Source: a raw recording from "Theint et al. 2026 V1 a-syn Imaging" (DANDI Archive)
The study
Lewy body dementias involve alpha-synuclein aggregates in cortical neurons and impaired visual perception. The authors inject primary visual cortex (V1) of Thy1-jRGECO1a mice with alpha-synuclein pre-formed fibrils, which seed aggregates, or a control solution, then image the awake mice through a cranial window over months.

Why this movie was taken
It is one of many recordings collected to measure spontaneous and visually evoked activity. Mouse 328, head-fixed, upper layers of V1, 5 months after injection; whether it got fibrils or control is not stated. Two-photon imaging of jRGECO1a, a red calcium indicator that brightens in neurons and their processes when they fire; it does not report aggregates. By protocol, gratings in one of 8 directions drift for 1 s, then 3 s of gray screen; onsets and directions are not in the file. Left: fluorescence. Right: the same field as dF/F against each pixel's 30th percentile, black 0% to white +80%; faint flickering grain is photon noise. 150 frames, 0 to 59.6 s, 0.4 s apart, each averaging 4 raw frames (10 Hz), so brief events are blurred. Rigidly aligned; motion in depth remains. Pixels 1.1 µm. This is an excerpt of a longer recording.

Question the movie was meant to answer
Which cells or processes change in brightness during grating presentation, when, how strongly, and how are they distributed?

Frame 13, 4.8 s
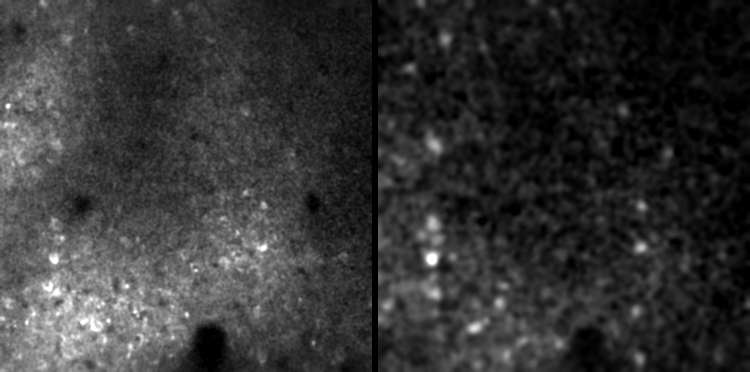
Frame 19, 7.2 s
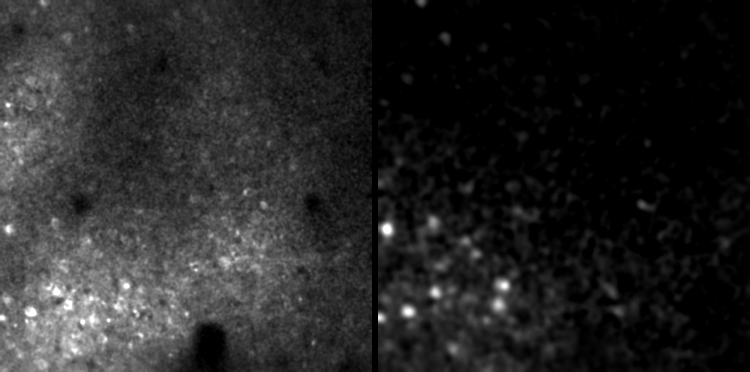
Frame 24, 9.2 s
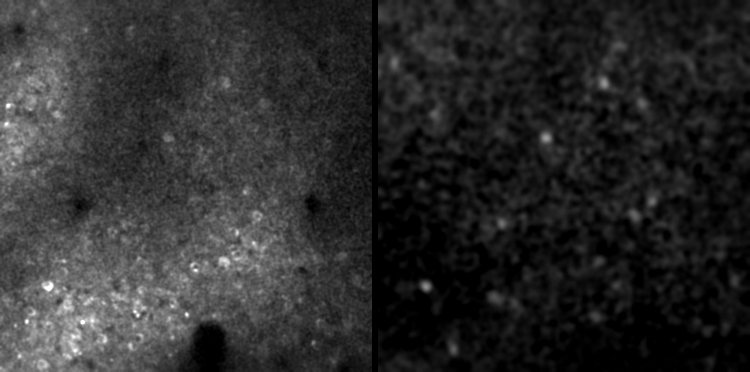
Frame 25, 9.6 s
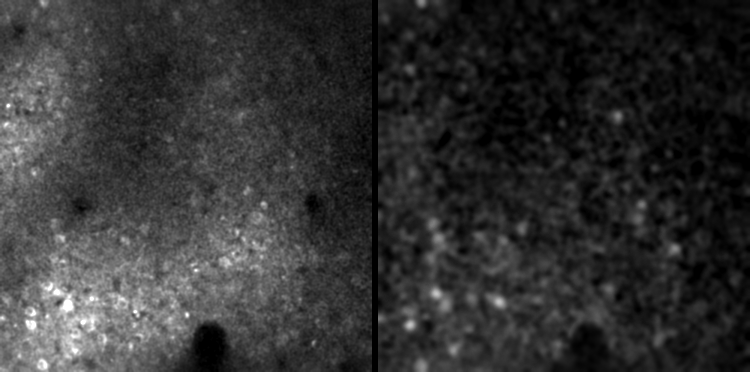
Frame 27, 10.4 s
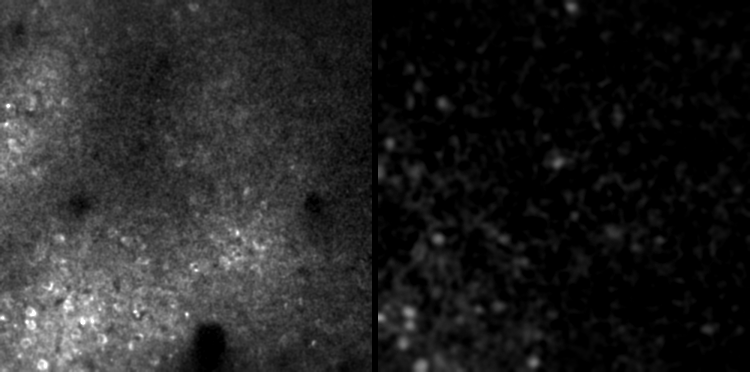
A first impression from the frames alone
The same group of corner neurons is recruited again in the 7.2 s and 15.2-15.6 s bouts, and partly at 41.2 s. The notes describe bouts of mostly different neurons. Matching positions between close-ups, at least five bright sites at 7.2 s (one on the upper border, one at the low outer side, one mid-corner and a stacked pair toward the vessel-like gap) reappear at the same places at 15.2 and 15.6 s. Several are also raised at 4.8 and 6.8 s, and three or so again at 41.2 s. The 7.2 and 15.2 s events are 8.0 s apart, or two stimulus cycles, and come about 1.6-2 s after the estimated grating onset, so after the grating should have ended. Positions and times are seen in the frames. Recurring spontaneous ensembles are known in visual cortex. Inference: this could be a preconfigured ensemble driven by arousal, an offset or rebound response, or a late response to one direction. A repeated depth shift bringing the same somata into focus is the main rival.

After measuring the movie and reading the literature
Same V1 neurons fire together in two bouts
In one corner of an awake mouse's visual cortex, 14 of 136 active sites light up in both of two brief bouts about 8 seconds apart, where about 4 would be expected by chance, but what drives the bouts cannot be told from this recording.

Untestable first: no running, pupil, stimulus log or depth stack is available, so cause cannot be decided. The source preprint could not be opened.

What is seen is solid. In the densely labelled corner, 14 of 136 active sites brighten in both the 7 s and 15 s bouts, where 4 are expected. The excess holds at all 16 thresholds tried and when traces are shifted by whole stimulus cycles. It is not unique: once cell and frame rates are kept and every pair of moments is searched, family-wise p is 0.115.

In frames that did not select them, these sites take part more than other corner sites at about 5 s (8/14 v 20/122) and 44 s (6/14 v 11/122), and marginally at 41 s (5/14 v 15/122). Sites that joined just one bout behave similarly, so this is a loosely co-active local population rather than a sharply bounded ensemble. The 41 s overlap is above chance with 15 s, not with 7 s.

The corner carries a 4 s rhythm matching the grating cycle, and both bouts fall late in it. They occur in 2 of 15 cycles; in the other 13 late windows at most 2 of the 14 sites fire, so a routine response to grating offset is out. A late response to one direction is not: two of 15 cycles is about one in eight. Outside the bouts the sites prefer the earlier phases, like their neighbours, so they probably follow the stimulus too; my earlier reading that they ignore its phase was wrong. Their joint firing at 5 and 44 s, at other phases, argues against a purely late response.

Focus remains a minor rival. Inactive pixels resemble each other between bouts mainly in the corner, but weakly elsewhere too. Sites start and fade at different times, and the main overlap survives removal of motion proxies (12 v 3.2). The same removal weakens the later recurrences.

I favour state-driven recruitment of a correlated local population, at about even odds. Similar excess recurrence is measured in 5 of 5 other movies, including black screen, with motion as a caveat. Recurring coactive groups in awake visual cortex are established (PMC8376248). Nothing here concerns alpha-synuclein: the injection is unknown. This is a real but ordinary example.

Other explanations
(1) Late or offset response to one direction, about 25%. For: both bouts are at the same late phase, two cycles apart; 2 of 15 cycles fits one direction in eight if order is shuffled; outside the bouts core onsets are phase-biased (p 0.011; 51 of 60 in fold index 0-5), as are other corner cells (p 0.0017), so these cells probably follow the stimulus. Against: the same sites join at 5.2 s, inside the inferred grating, and 44 s, at other phases; the corner is on average lowest late in the cycle; repeats 32 s later are at chance (3 v 2.6), which excludes only a fixed 8-direction order. My first count of onsets over all phases (p 0.79) was inflated by the two defining bouts and is withdrawn as evidence.
(2) Ordinary grating response with fluctuating gain and response lag, about 12%. For: 4 s rhythm and phase bias. Against: main bouts are late.
(3) Depth shift, about 13%. For: never-active pixels resemble each other between bouts, in the corner (18 v 39 r 0.20; 14 v 39 r 0.31) and weakly elsewhere (19 v 39: right 0.08, 98.9th percentile; top 0.05, 98th; 14 v 39: right 0.10, 99.8th); corner match to template is low at 17-18 and 39, though it falls with activity itself (r -0.72), and the right cluster is 8th percentile at 39. Against: right cluster match is 92nd, 95th and 55th percentile at 19, 20, 40; sites start and decay at different times; overlap survives regression on motion proxies (12 v 3.2 expected). That regression also shrank core dF/F (frame 14 0.28 to 0.17, frame 104 0.17 to 0.05, frame 111 0.11 to 0.03) and removed the 7 v 44 s overlap (p 0.069), so the later recurrences are less safe. No z-stack exists to settle it.

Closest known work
Nearest: PMC8376248 (opened at matching passages): two-photon imaging of layer 2/3 visual cortex in awake mice; coactive groups recur in spontaneous and grating-evoked activity, over half stable over weeks. Same: recurring coactive V1 groups. Differs: GCaMP6, one direction, 5 min sessions, formal ensemble detection. Left as new: only one further example, in a jRGECO1a mouse of unknown injection.
PMC4537103 (opened at passages): delayed V1 reactivation after brief flashes, not evident in LFP for flashes over 200 ms; poor match to 1 s gratings.
PMC8643497 (opened at passages): fibril-seeded mice, somatosensory cortex, higher pairwise correlation during whisking only; no recurring group; injection here unknown.
PMC11015011, PMC5883328: openings only.

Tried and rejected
All-site frame correlation: r only 0.20, 99.9th percentile. Fixed-order same-direction repeat at 32 s: chance. Ordered replay: not established. Lateral shift: size unrelated to active count (r -0.01). Phase-independence of core onsets: withdrawn after excluding the defining bouts. Matching cells to the 4-month movie: not possible. Processing: fixed baseline and contrast apply to every frame alike, no duplicate frames, and the overlap was measured in the left panel, so averaging, display or the dF/F panel could not create it; averaging hides order within 0.4 s, the single plane leaves depth motion open, and the 60 s excerpt limits the number of bouts.

